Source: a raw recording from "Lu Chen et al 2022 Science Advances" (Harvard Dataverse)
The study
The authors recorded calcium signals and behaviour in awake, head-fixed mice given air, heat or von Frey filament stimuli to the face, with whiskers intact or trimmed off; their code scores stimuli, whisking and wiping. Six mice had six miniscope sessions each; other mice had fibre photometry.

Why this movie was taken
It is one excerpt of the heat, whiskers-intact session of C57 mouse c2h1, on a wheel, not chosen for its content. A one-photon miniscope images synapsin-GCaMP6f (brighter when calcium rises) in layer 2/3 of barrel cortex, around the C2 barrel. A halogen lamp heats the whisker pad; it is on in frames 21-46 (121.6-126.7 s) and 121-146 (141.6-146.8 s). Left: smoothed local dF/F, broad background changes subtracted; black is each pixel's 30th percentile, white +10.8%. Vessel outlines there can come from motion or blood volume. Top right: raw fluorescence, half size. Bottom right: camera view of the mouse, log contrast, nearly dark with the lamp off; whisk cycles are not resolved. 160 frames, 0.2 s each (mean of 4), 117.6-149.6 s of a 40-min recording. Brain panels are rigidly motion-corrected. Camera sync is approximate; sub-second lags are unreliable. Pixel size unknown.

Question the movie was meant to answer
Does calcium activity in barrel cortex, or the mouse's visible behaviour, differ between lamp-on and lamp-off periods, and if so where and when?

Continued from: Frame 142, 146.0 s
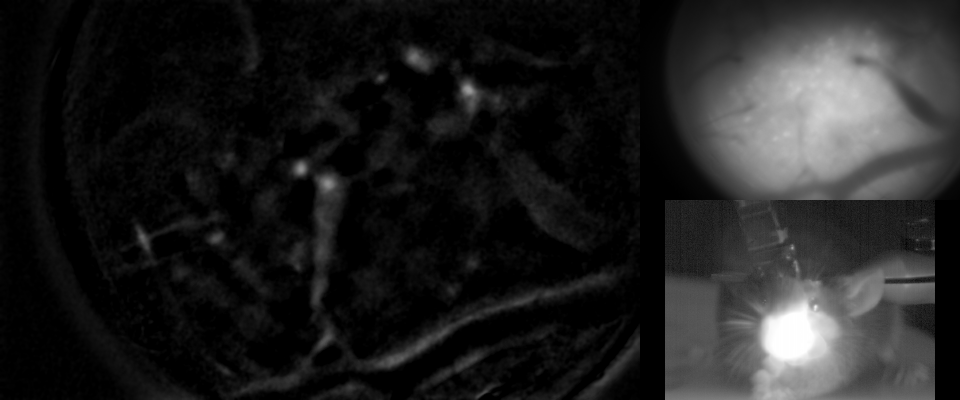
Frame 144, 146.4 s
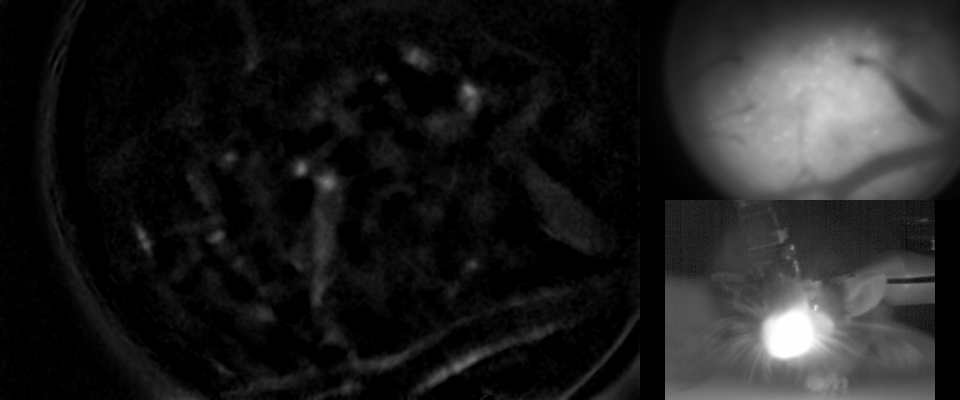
The mouse turns its brief forelimb lift into whole-body movement and probably whisking, while layer 2/3 neurons show no matching surge. The pale, probable forelimb mass beside and below the snout shrinks away by 146.2 s, leaving both paws together beneath the chin. By 146.4 s the paws have shifted sideways and the trunk has swung into view, as in stepping or twisting. This fits a quick wipe followed by locomotion or escape from heat, but glare still hides any snout contact.

The whiskers meanwhile sweep into wide, curved fans under steady lamp light, so this change reflects real movement. Such movement should drive follicle afferents, yet the same few cells stay active: the upper ones dim slightly and none gains more than weakly. GCaMP6f's rise and uncertain sync could hide a response this recent.

The lower vessel's bright edge swaps sides and the optical rim sharpens as the trunk swings, most likely through brain displacement.

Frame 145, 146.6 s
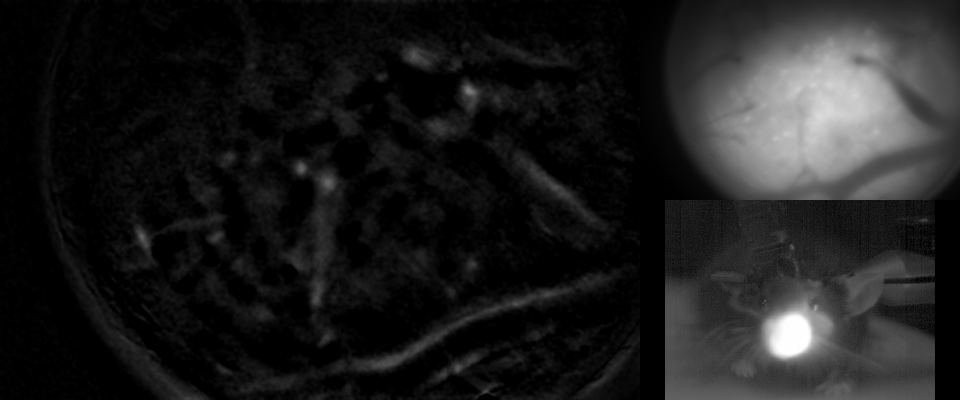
The mouse carries on from the brief forelimb lift into stepping or bracing, and the tissue's diffuse fluorescence starts to rise while individual layer 2/3 neurons still show no surge. The forepaws, together beneath the chin 0.2 s ago, are now planted wide apart on either side of the snout. The trunk has shifted again and the ear has changed shape. No paw is on the visible face, so this looks like locomotion or a postural push rather than another wipe. The broad whisker fans have thinned to fainter, more swept hairs, probably through continued whisking, although the lamp is beginning to dim and hides some of them.

Raw fluorescence across the field climbs about 5% in this step, as it did when the mouse began stepping before the first heating. Movement-linked neuropil or out-of-focus calcium could produce this, though in other mice even a calcium-insensitive fluorophore brightens slightly at locomotion onset (PMC12119086). The same few neurons stay visible, but the upper pair and a left-group cell dim slightly. What brightens locally is thin and linear: the margins of the oblique and lower vessels, and fine lines at the upper right and far left. Such simultaneous edge changes during a trunk movement fit brain displacement, so the faint patch appearing near the oblique vessel's tip is not secure evidence of spiking.

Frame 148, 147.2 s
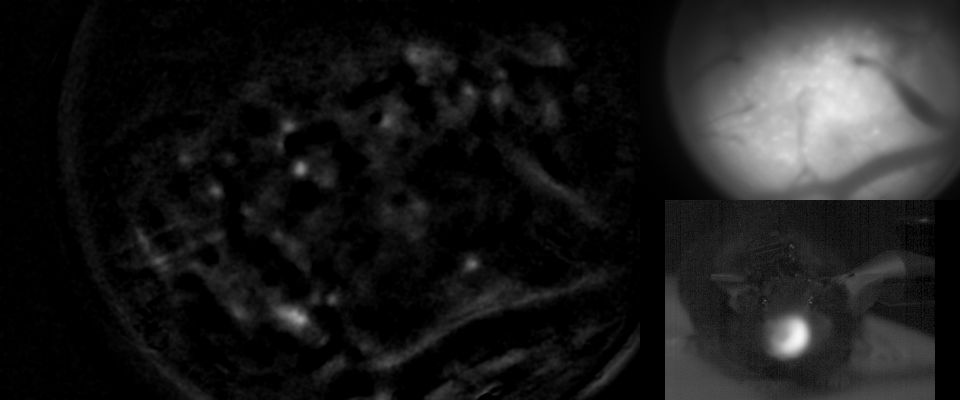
Layer 2/3 now starts to recruit more neurons, modestly, about a second after the mouse broke its stillness and just as the lamp goes out. By 147.0 s compact GCaMP6f spots rise in the lower-left group, which becomes brightest by 147.2 s. Cells at the upper right and one above the large lower vessel also strengthen. The active set roughly doubles from its low point but remains less than half the size it had at the first lamp onset. Raw fluorescence of the whole tissue climbs a further 7%, so the diffuse signal rises before most single cells do.

The paws and trunk keep changing position as the light fades, probably in stepping, and no wipe is visible. Whisker reafference and arousal during movement probably drive this activity, with GCaMP6f's rise adding lag. Recruitment after the first lamp period also came with movement, but lingering heat or skin cooling cannot be excluded.

The central vessel's streak vanishes as the tissue around it brightens, and the optical rim shifts, so brain displacement continues. The spot at that vessel's tip fades with the streak, making its reading as a neuron less secure. Crossed lines at the far left are also probably displacement.

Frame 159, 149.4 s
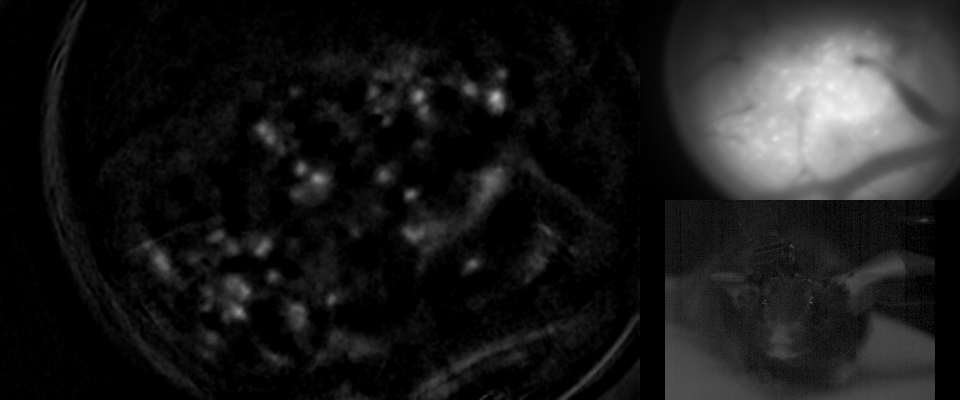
Layer 2/3 recruits its broadest set of neurons in this second trial after the lamp has gone out, while the mouse keeps moving, though the set is still only about half the size reached in the first trial. An upper-centre cluster flares by 148.0 s, many compact GCaMP6f spots join by 148.6 s, and upper-right cells climb to the end of the interval. The bright lower-left cell meanwhile fades as neighbours take over. These spots also stand out in the raw image, supporting real calcium rises.

The trunk repeatedly swings from side to side, probably as the mouse runs or steps, and no wipe is visible, unlike the strokes that followed the first heating. Locomotion, whisker reafference and arousal are the likeliest drivers of this rise. With only two trials, lingering heat or skin cooling cannot be excluded.

The central vessel looks dark around 148.0 s, but in the raw image it is brighter than at rest; the tissue beside it has brightened more, so dilation is not shown. The curved band left of the oblique vessel may combine neuropil or out-of-focus neurons with blood-volume change. By 149.4 s the shifted optical rim again signals brain movement.

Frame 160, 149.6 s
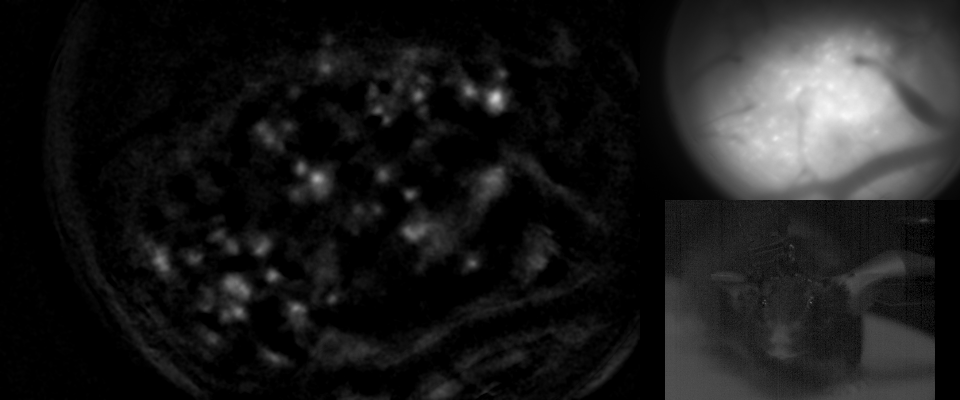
Layer 2/3 stays moderately active three seconds after the lamp went out, as the mouse keeps moving. Most of the same neurons persist, including the bright upper-right cell and the one left of the central vessel's tip. A few upper cells dim, while a compact spot emerges at the upper edge and weak ones join the lower-left group; so small a turnover in 0.2 s mostly reflects lingering calcium. The trunk's flank shifts again, probably in running or stepping, with no paw on the face.

The optical rim fades while the lower vessel's edge splits into parallel lines, so brain displacement continues. The curved band breaks into two patches, still uncertain as neuronal firing.

Across both trials, lamp-on time alone does not predict cortical activity. The first heating held one of the two broadest, brightest episodes, which outlasted visible stepping; the other came with face strokes and stepping 4-7 s after that lamp. The second heating, in a still mouse, held almost the least. Heat's clearest behavioural correlate is a paw lift a little over four seconds into each lamp period, but the mouse also wiped its face before the first lamp and for several seconds after it. Two trials cannot exclude a delayed, weak or state-dependent heat signal.

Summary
In barrel cortex, layer 2/3 neurons combine whisker input, relayed through brainstem, thalamus and layer 4, with movement and arousal signals. Heat reaches the brain through other trigeminal fibres. Before heating (117.6-120.4 s) the mouse groomed its face with both forepaws; it then stepped, and layer 2/3 activity and diffuse fluorescence began to rise before the lamp. During the first lamp period (121.6-126.7 s) active cells grew from about 22 to 37 of 114 tracked spots, in staggered fashion, and stayed high at 124-125 s although stepping had stopped. The paws reached the snout at 126.3-126.5 s as activity was already falling. With the lamp off, the mouse wiped its face again (128.1-131.1 s) and stepped; activity dipped, then peaked again at about 133.5 s (43 spots), and faded as the mouse sat still. The second lamp period (141.6-146.8 s) began in this quiet state and only sparse bouts followed (about 8 spots) until the mouse lifted a forelimb at 145.8-146.0 s and then stepped. A weaker recruitment developed from 147.0 s (up to 19 spots), with continued movement.

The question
The movie answers partly. Layer 2/3 shows no consistent lamp-on change. Neither onset brought a prompt, separable response: the first continued a rise that preceded the light, and the second left activity unchanged (141.6-142.0 s). The first heating held one of the two broadest and brightest episodes, across the upper field, around the central vessel and at the lower left (122-126 s); the other came with the lamp off (130.9-134.5 s), alongside face strokes and stepping. The second heating held almost the least activity. Two nearly still periods under the same lamp, 124.2-125.7 s and 142.6-145.6 s, thus differ more than fourfold, so recent movement, arousal or unseen whisking must matter, and heat alone is not sufficient. In single excerpts from three other mice with whiskers, activity rose one to three seconds into five of six lamp periods, so a heat-related contribution is not excluded, though their movement was not controlled. Behaviour differs suggestively: a paw lift came 4.5 s and 4.2 s into the heatings, a likely and a probable wipe. But the mouse also stroked its face before the first lamp and at 128.1, 129.3, 130.7 and 131.1 s, so wiping is not confined to lamp-on time. The later strokes may be a delayed reaction to heat or grooming. Two trials, darkness, glare and unresolved whisking leave weak or delayed heat signals open.

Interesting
1. Raw fluorescence of the whole tissue rose when the mouse began to step (about 16% from 120.0 to 122.0 s; again from 146.4 s) and fell as it sat still. Vessels look darker or brighter against this changing background; the central vessel itself changed in the same direction, less strongly, so these frames do not show dilation or narrowing. Neuropil calcium linked to movement is my first guess, with moderate confidence, but movement can alter even calcium-insensitive fluorescence (PMC12119086). Imaging such a fluorophore and haemoglobin absorption with wheel speed would test it.

2. Lower-left neurons strengthened after both lamp periods (132.3-133.5 s, 147.0-147.2 s), but mostly different cells led each time, and some of the first set returned only weakly by 149.4 s. A shared whisker or movement input to the area is possible, as is skin cooling. Confidence is low. Mapping barrels and comparing matched running with and without heat would separate these.

3. During stillness, neighbouring neurons flared in turn (the upper-centre pair, 134.7-137.3 s). This could reflect local circuit competition, unseen whisking or chance. Confidence is low. Two-photon imaging with fast infrared whisker video, compared against shuffled event times, would test it.

